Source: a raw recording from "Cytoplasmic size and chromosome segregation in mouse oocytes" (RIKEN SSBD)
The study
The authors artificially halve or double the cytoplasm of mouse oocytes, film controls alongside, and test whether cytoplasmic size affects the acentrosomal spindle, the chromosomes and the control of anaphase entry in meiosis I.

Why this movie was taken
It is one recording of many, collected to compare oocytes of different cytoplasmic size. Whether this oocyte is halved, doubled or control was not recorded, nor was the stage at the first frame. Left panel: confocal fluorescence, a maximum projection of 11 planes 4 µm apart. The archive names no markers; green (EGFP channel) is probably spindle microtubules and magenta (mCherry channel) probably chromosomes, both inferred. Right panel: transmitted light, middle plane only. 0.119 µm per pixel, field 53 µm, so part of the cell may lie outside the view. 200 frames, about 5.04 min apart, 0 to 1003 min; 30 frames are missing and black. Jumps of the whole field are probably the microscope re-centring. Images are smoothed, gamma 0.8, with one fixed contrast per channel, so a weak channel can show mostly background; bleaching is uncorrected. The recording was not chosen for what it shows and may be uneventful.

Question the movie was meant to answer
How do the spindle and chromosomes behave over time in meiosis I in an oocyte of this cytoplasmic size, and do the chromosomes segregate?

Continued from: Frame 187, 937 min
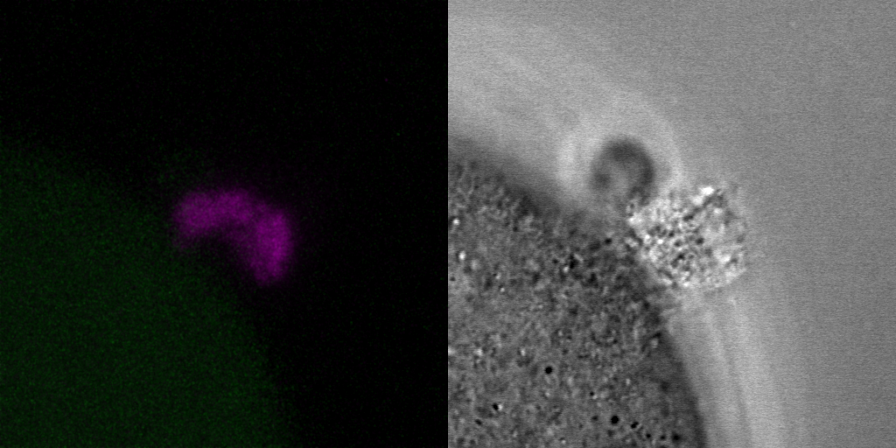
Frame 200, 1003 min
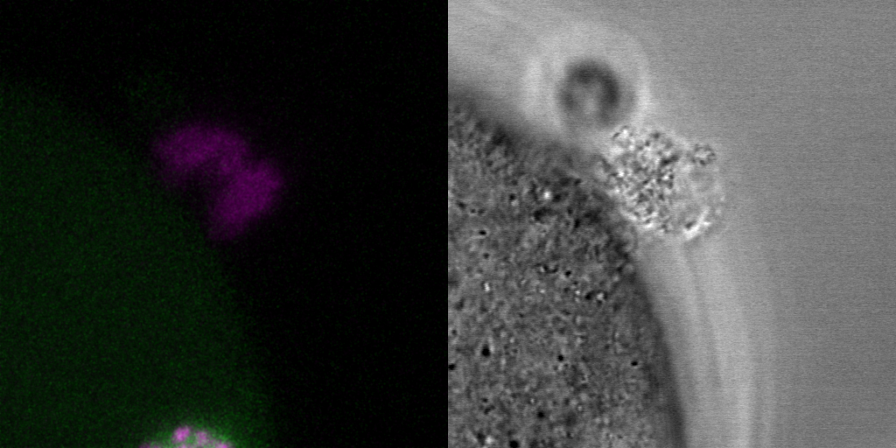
The oocyte is still alive and in meiosis II, most likely in metaphase II arrest. About 8 h after anaphase I onset, the edge of its spindle comes back into view as the whole field shifts: microtubules alone at 958 and 988 min, then with chromosomes at 1003 min. A few compact, bright chromosomes sit in strong microtubule signal, with no nucleus re-formed. This fits arrest maintained by high Cdk1 activity and Emi2 restraint of APC/C, known from other work, but too little of the spindle is visible to check alignment or count chromosomes.

The dead polar body keeps degrading passively. Its chromatin dims and blurs, and its two swollen lobes stay about 7 µm apart, so the groups did not merge. A clear, rimmed compartment appears in the granular remnant, perhaps a swollen vesicle or membrane ghost.

The rounded neighbour stays intact and keeps weak microtubule-channel signal but shows no chromosome mass of its own. It therefore has a sealed membrane and is probably a polar body fragment without chromosomes, though its origin was not seen.

Homologues did segregate into two groups here, but their equality remains unproven.

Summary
This mouse oocyte matured from prophase I into meiosis II. At 0 min two germinal vesicles shared the view. The nucleus that stayed in view broke down between 35 and 40 min, as expected from Cdk1 activation. Without centrosomes, the oocyte built a microtubule ball around its chromosomes by 101 min, probably through chromatin- and organizing-centre-driven nucleation and motor sorting. An elongated shape at 252–333 min was lost by 343 min, probably because the spindle tilted toward the viewer, and about 20 bivalents were countable by 428 min, most likely in a plate seen nearly end-on.

Anaphase I began between 499 and 504 min, as expected when separase cuts arm cohesin. Two chromosome groups were distinct by 539 min, and one was in the polar body by 585 min. The spindle bridge signal vanished by 600 min, and a new array held about 20 retained chromosomes by 640 min. The polar body's chromosomes clumped into two groups, and it lysed between 897 and 902 min. The oocyte survived, with compact chromosomes in microtubules at 1003 min.

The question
The movie answers this partly. The chromosomes do segregate: the inner group and polarised spindle appear at 529 min, the partner group at 539 min, and the polar body contains its set at 585 min. About 20 bivalents (428 min) and about 20 retained chromosomes (640 min) are compatible with equal segregation, but overlap and the uncountable polar set leave accuracy unproven. Alignment probably succeeded: at 428–444 min the chromosomes change focus steadily across the group, as a sloping plate would, and by 454–499 min most lie in one focal plane. Another oocyte from the same session looked the same shortly before its anaphase, after a clearly bipolar side view. The poles themselves were never seen side-on here. Anaphase began about 7.7 h after breakdown; that other oocyte took about 8 h. Cytoplasmic size was not recorded, but the cortex fits a circle about 88 µm across, against 70–80 µm for normal mouse oocytes (PMC4728387), so this is probably an enlarged, fused cell. One oocyte without an identified control cannot show a size effect.

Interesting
Two nuclei apparently shared one enlarged cytoplasm at 0 min, yet one spindle carried about one chromosome set. Fusion of two nucleated oocytes could leave a second spindle out of view; a membrane outside the focal plane could also have been missed. I am moderately confident about shared cytoplasm and unsure about the second nucleus's fate. Whole-cell imaging with a membrane dye and tracking of both nuclei would test this.

The polar body's chromosomes formed two linked groups by 680 min, then stopped separating. This could be an abortive meiosis II-like division or collapse during deterioration, which I favour with low to moderate confidence; another oocyte's polar body chromosomes also clumped into an uneven band. Kinetochore and cohesin markers would show whether sister chromatids parted.

The polar body lost about 98% of its soluble signal within 5 min while the oocyte, and a small rounded body beside it, kept theirs. I am fairly confident these cytoplasms were already sealed apart, but full abscission is unproven. Photoactivating a soluble protein in the polar body after bridge loss, with a viability dye and membrane marker, would test both.

